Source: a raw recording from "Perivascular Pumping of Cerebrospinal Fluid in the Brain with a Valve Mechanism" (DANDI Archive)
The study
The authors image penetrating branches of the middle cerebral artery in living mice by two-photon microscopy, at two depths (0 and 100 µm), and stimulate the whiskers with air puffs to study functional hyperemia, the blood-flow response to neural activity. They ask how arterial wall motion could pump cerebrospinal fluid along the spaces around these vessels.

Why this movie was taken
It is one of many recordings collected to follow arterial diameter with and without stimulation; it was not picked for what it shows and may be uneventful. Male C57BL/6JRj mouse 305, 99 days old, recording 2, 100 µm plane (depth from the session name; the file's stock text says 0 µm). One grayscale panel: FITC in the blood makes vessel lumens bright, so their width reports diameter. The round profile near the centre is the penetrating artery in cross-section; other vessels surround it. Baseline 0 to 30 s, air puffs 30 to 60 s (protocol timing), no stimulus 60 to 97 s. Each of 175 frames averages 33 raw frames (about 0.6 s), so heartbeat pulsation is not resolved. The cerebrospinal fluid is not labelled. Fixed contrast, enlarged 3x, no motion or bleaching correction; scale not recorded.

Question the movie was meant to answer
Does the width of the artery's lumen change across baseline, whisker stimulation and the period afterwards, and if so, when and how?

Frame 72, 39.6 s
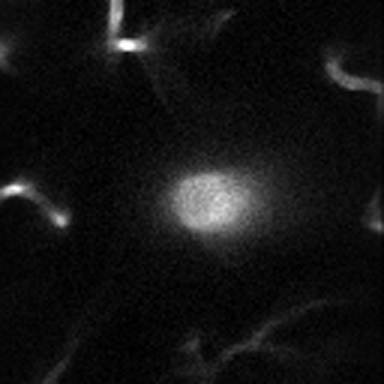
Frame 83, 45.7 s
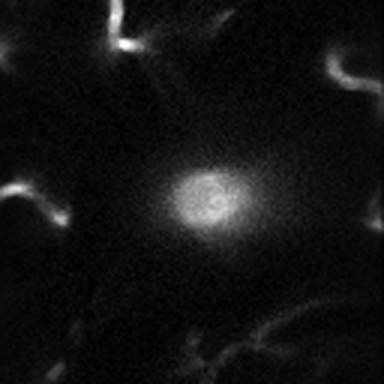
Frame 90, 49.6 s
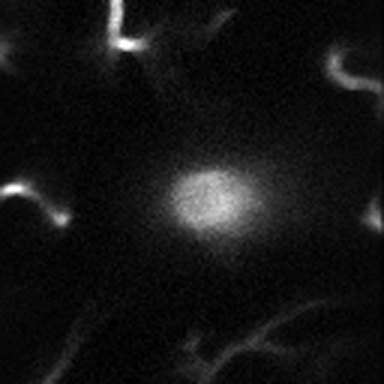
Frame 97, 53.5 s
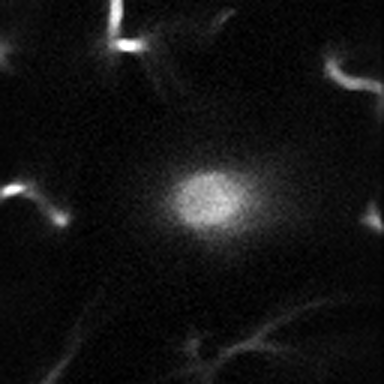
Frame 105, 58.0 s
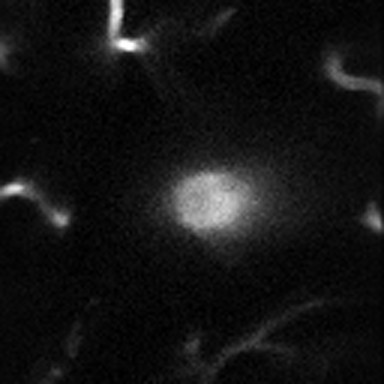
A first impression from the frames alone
Arterial dilation comes in repeated waves during a nominally continuous stimulus. Seen in frames: the measurements in the notes give a cross-section about 30% above baseline at 40-41 s, 9% at 46.8 s, 27% at 49.6 s, 5% at 55.8 s, 22% at 58 s, 34% at 63.0 s, and near baseline by 71.4 s. All four borders take part in the largest wave. The two baseline cycles covered by the notes show no comparable oscillation. Inference: the stimulus may have started or strengthened a vasomotion-like oscillation, or bouts of running or arousal may have driven each wave. Repeated filling and emptying of the perivascular space would move cerebrospinal fluid differently from one sustained dilation. The next recording of this artery did not repeat the pattern, so one trial cannot fix the cause.

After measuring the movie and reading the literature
Brain artery widens in bursts during whisker puffs
In 3 of 6 recordings (2 of 3 mice), an artery entering the brain widened in three separate bursts around a 30-second run of whisker air puffs instead of staying open; what triggered each burst could not be tested.

In 3 of 6 recordings, from 2 of 3 mice, the penetrating artery does not open once and stay open around the whisker puffs but widens in three separate waves. In the main movie lumen area peaks at +38% (40.7 s), +29% (49.6 s) and +39% (63.0 s), with troughs of +15% and +8% against a baseline spread of 1.9%. The first reader's 58 s wave is a shoulder. All sides move outward, unevenly, four edge levels agree, and the other vessels' appearance predicts almost none of it. The observation is confirmed.

The cause is untested, because no puff times, running, pupil or sham recordings were available. I favour separate drives during the puffs (puff onset, movement or arousal, uneven puff delivery) at about 0.55, over vasomotion set off by the stimulus at about 0.25. Supporting this, none of six baselines holds a wave of 8% or more, gaps are uneven (4.8 to 15.6 s), and the two recordings of mouse 311 peak at 35.2, 45.8, 59.9 s and 34.7, 44.3, 59.9 s. That agreement is suggestive only: a post hoc placement test gives 0.03, but the derivative test gives 0.08.

Several results count against a general claim. The same artery did not respond in its later recording, which narrowed by about 7% and then widened once, +11%, without stimulus. Recording 3 of mouse 305 had one weak peak, and mouse 315 none clear of its noise. One mouse 311 recording loses its middle wave at the strictest cut. Mouse 305 and mouse 311 do not align in time, though mouse 305's clock is uncertain. Image shifts gave no consistent sign of movement: 2 of 12 tests below 0.05, uncorrected. In mouse 311 the surroundings change with the artery, which may be pushed tissue but was not separated from depth motion. Averaging over 0.56 s cannot create waves of this duration.

The nearest paper opened, PMC9780254, already reports early and late dilation to 30 s puffs and running at onset and offset. What remains is the three-wave shape in single recordings, in half of a small sample. The likely source papers could not be opened and may plot it. Simulations suggest that dilation exchanges perivascular fluid (PMC7441569); no fluid was labelled here, so any effect on cerebrospinal fluid is inference.

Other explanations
1. Stimulus-triggered or enhanced vasomotion near 0.1 Hz (about 0.25). For: first two gaps 8.9 and 8.6 s in main; mean gaps are within the slow range. Against: gap CV 0.20 to 0.34 (only 2 or 3 gaps per movie), similar timing in mouse 311, no ringing afterwards. Too few cycles to exclude.
2. Two-phase functional hyperaemia as in PMC9780254 (about 0.12). For: early and late peaks in mouse 311, fits recording 9 at the 10% cut. Against: a middle wave in recording 2 and main.
3. Spontaneous waves unrelated to puffs (about 0.05). For: lone wave at 84.7 s in recording 4. Against: 0 of 6 baselines at cuts of 8% or more.
4. Depth motion, focus or threshold artefact (about 0.03). Against in main: checks. For: in mouse 311 recording 2 landmark change tracks area (-0.96) and in recording 9 dx does (0.89); this may be tissue pushed by dilation, but the landmark test was run only on main.
Processing: averaging 33 raw frames (0.56 s) cannot make waves lasting 5 to 10 s; residual heartbeat is expected to be far smaller (inference, raw frames not available). Maximum projection is not used. The excerpt drops only the last 25 of 5800 raw frames.
Clock: mouse 305's file runs 98 s but is labelled 90 s. Rescaling leaves later peaks 0.5 and 2.1 s from mouse 311's, but the trace match stays non-significant (p = 0.20, 0.38).

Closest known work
Nearest: PMC9780254 (opened): awake mice, 30 s whisker puffs, penetrating arterioles. Same: early and late dilation components, two smooth-muscle calcium falls (about 2.5 s and 20-30 s), running at onset and offset. Differs, and what is left as new: three waves with partial recovery in single recordings, in 3 of 6 recordings; their single trials were not seen.
PMC9010417 (opened): locomotion timing alters whisker-evoked blood responses; wide-field, no repeated waves in passages read.
PMC11023696 (opened): rhythmic visual stimulus entrains vasomotion at its own 0.25 Hz; differs in stimulus and frequency locking.
PMC7441569 (opened): simulated dilation exchanges perivascular fluid; no repeated waves in passages read.
PMC12604857 (opened): nNOS neurons and vasomotion, 5 s stimuli.
PMC12567072 (opened): endfoot valve model, 0.01 to 10 Hz.
PMC12715225 (not opened, abstract): vasomotion near 0.1 Hz in anaesthetised rats.

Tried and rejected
Rejected as causes in main: lateral shift, landmark change, edge threshold, saturation, duplicate frames. Tested and not supported: shared timing between mouse 305 and mouse 311; a consistent movement increase before upstrokes. Withdrawn after the recheck: image shifts in mouse 311 as evidence for movement. Not run: spectral power (about three cycles only), landmark model on mouse 311, sham comparison, raw-frame reanalysis.

